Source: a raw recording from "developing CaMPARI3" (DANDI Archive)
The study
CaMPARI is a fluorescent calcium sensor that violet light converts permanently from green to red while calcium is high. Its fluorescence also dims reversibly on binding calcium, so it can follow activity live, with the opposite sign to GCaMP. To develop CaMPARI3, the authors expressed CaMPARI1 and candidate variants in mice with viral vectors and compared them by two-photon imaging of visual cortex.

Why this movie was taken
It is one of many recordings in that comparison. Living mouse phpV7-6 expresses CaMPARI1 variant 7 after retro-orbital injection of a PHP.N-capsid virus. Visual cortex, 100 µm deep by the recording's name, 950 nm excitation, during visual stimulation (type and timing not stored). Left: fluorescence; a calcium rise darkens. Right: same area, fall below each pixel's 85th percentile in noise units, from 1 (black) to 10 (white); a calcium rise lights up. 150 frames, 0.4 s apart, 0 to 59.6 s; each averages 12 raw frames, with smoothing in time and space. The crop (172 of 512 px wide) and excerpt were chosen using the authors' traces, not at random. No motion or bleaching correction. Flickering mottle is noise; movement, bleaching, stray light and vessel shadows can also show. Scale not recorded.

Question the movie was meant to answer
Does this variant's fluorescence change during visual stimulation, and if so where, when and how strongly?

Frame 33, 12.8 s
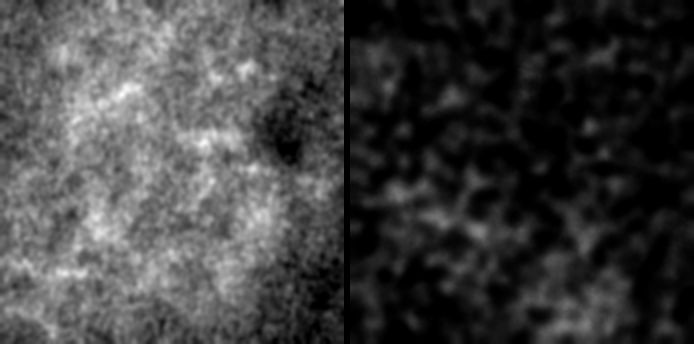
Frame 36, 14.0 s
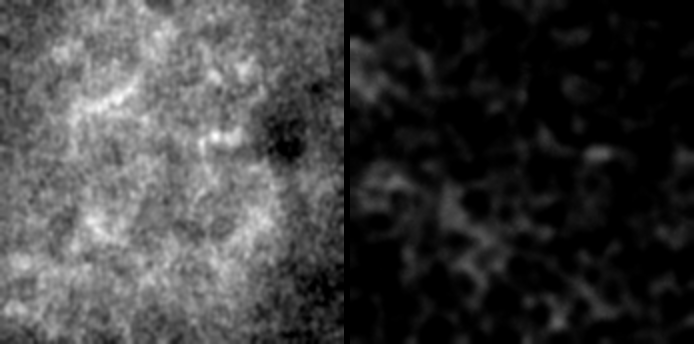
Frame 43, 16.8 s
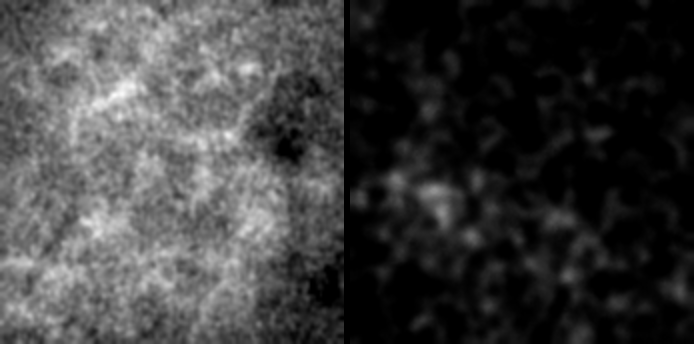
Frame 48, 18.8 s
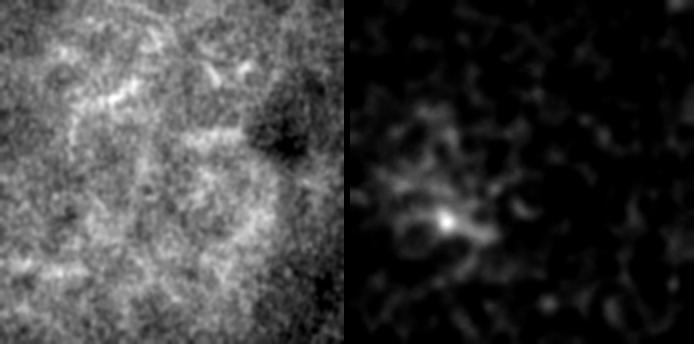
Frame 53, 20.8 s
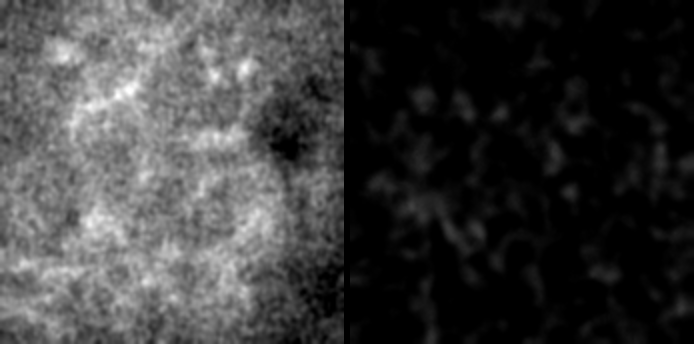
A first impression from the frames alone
A forked, local dip with a saturated node, the best candidate for a dendritic or peri-somatic calcium transient. Frames: a narrow fork forms by 18.0 s, keeps its outline while its node climbs to the top of the fall map at 19.2 to 19.6 s (about 16% fall), and is about two thirds recovered by 20.8 s. The arm away from the vessel follows no brighter process, and the last remnant at 20.4 to 20.8 s is an oblique streak, steeper than the peak arm. Inference: connected processes load together and one clears last. A process too dim to see at rest, or one just out of plane, could explain the unmatched arm. Recovery looks faster than calcium release from purified CaMPARI1 cited in the notes, so either this variant or the warm brain speeds release, or part of the change is movement.

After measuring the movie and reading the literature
A local calcium dip, its fork unproven
In a living mouse's visual cortex, one small bright structure and the tissue around it dimmed by up to about 16% for a few seconds and did so again 8 seconds later, most likely because calcium rose there, but the forked outline seen in one of these events is not clearly more than noise.

Two limits come first. No calcium-insensitive channel, z-stack or stimulus record exists, so calcium as the cause is inferred. And the one test of the forked outline that could be run came out against it.

Neurons carrying CaMPARI dim when calcium rises. A bright irregular structure away from the vessel loses 16.0% of its fluorescence at 19.2 s and regains 66% of that by 20.8 s, while the whole field loses 1.9%. The dimmed patch deeper than 8% covers 497 pixels; nothing outside it exceeds 92 in any of 144 maps. The same site dims by 15.2% at 27.2 s and more weakly at 54-57 s. So the local dip is real, in 3 of 3 episodes at one site, in one movie of one animal.

The fork is weaker. Flanking spots fall 13.7% and 11.4%, the first with no brighter process beneath it. But once a smooth node and halo are subtracted, arms on both sides are no stronger than quiet-frame noise would give (p = 0.12; conservative, and the fit was imperfect). The shape is seen in 1 of 3 episodes and 0 of 5 other movies. The last steep streak lasts one frame. The order in which the arms peak and clear reverses between the two strong events, so 'load together and one clears last' is not supported.

Movement is unlikely. Shifts are at most 0.3 pixel, field-wide and locally, structure elsewhere is unchanged, neighbouring bright processes fall 2-4%, and shift with focus terms explains 7% of the pattern. A small lateral shift does coincide with the first event, and a local axial shift cannot be excluded. A dendrite or the edge of an out-of-plane cell body is likeliest; an astrocyte is the main rival because of the bushy outline and shifting hotspots.

Recovery half-times of 0.96-1.35 s are shorter than the 2.4 s implied for purified CaMPARI1. Variant 7 and warm tissue may explain this; dips in two other variant-7 mice recover by half in 1.2-2.8 s.

Processing matters. Crop and excerpt were chosen to include the clearest dip, so finding one is expected and says nothing about frequency. Averaging 12 raw frames with 0.4 s smoothing makes neighbouring frames share noise, which can make a chance fork look persistent; 3-pixel smoothing in the right panel can join specks into arms. A single plane cannot show connection.

Live dimming of CaMPARI in mouse visual cortex is published (PMC9871923). What is left is one more local, repeating dip, with variant 7: ordinary, and modest in interest.

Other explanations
1. Fork is chance texture on a round node and diffuse halo, about 65% for the shape only. For: p = 0.12; weak fine-scale match to event 2 (0.17-0.30, quiet SD 0.10); 0.4 s smoothing makes adjacent frames share noise. Against: imperfect, conservative test; left-arm residual 3.3% is about twice the patch residual SD of 1.6%.
2. Glial (astrocyte) calcium, about 25%. For: compact patch with irregular bright centre, bushy halo and changing hotspots over seconds, like visual-cortex astrocyte domains. If the 300 um field of PMC9871923 applied, about 35 um across (inference). Against: PHP.N with a SYN1 promoter in PMC10570384, though the promoter here is unrecorded; cell-body-like dips in the other variant-7 animals.
3. Lateral, axial or local tissue movement, about 8%. Evidence as in best_explanation.
4. Haemodynamic shading or laser fluctuation, about 3%. Against: vessel region -1.5%, field -1.9%.
5. Display saturation explains only the flat white node.
6. Visual drive: not testable; phase-folding at 6-16 s gave no consistent peak.
The calcium, movement and shading figures concern the dip; glial is a sub-case of calcium; item 1 concerns only its outline.

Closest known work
NEAREST: PMC9871923 (opened, passages read): CaMPARI1 and CaMPARI2 as live negative-going sensors in mouse V1, 950 nm, 30 frames/s, 512x512, about 300 um field; median peak response about -0.105 for CaMPARI1. Same: sensor family, region, sign, size. Differs: cell traces; no forked or dendritic event in passages read. What is left as new: only a local, repeated dip at a non-somatic-looking structure with variant 7.
PMC6202339 (opened, passages): CaMPARI1 k_off 0.29 per s purified; V1 neuron traces with CaMPARI2.
PMC6974354 (opened, passages): V1 layer 5 tuft, GCaMP6; mostly global tuft transients, branch-specific under 3%. Differs: identified cells, positive sensor.
PMC4632942 (opened, passages): visual-cortex astrocyte domains and hotspots; main cellular rival.
PMC10570384 (opened, passages): PHP.N-SYN1-flex-CaMPARI2, vector background.
PMC7982875 (not opened; abstract): TubuTag, dendritic calcium by permanent photoconversion.

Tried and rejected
Shift and focus regression as cause: rejected. Local registration with node masked: no jump large enough. Global or vessel dimming: rejected. Fork beyond node plus halo: not shown, p = 0.12. Fork repeating as a fixed shape: not supported. Fixed order among arms: reversed in event 2. Stimulus locking: inconclusive. The peak-finding in a check put the rec_15979951 site on the crop edge; it was re-measured at three interior sites. Positive control: the same measures find cell-body-like dips elsewhere. Uniqueness: a spot at (124,32) reaches 15.3% at f143, so local dips occur elsewhere in the movie.

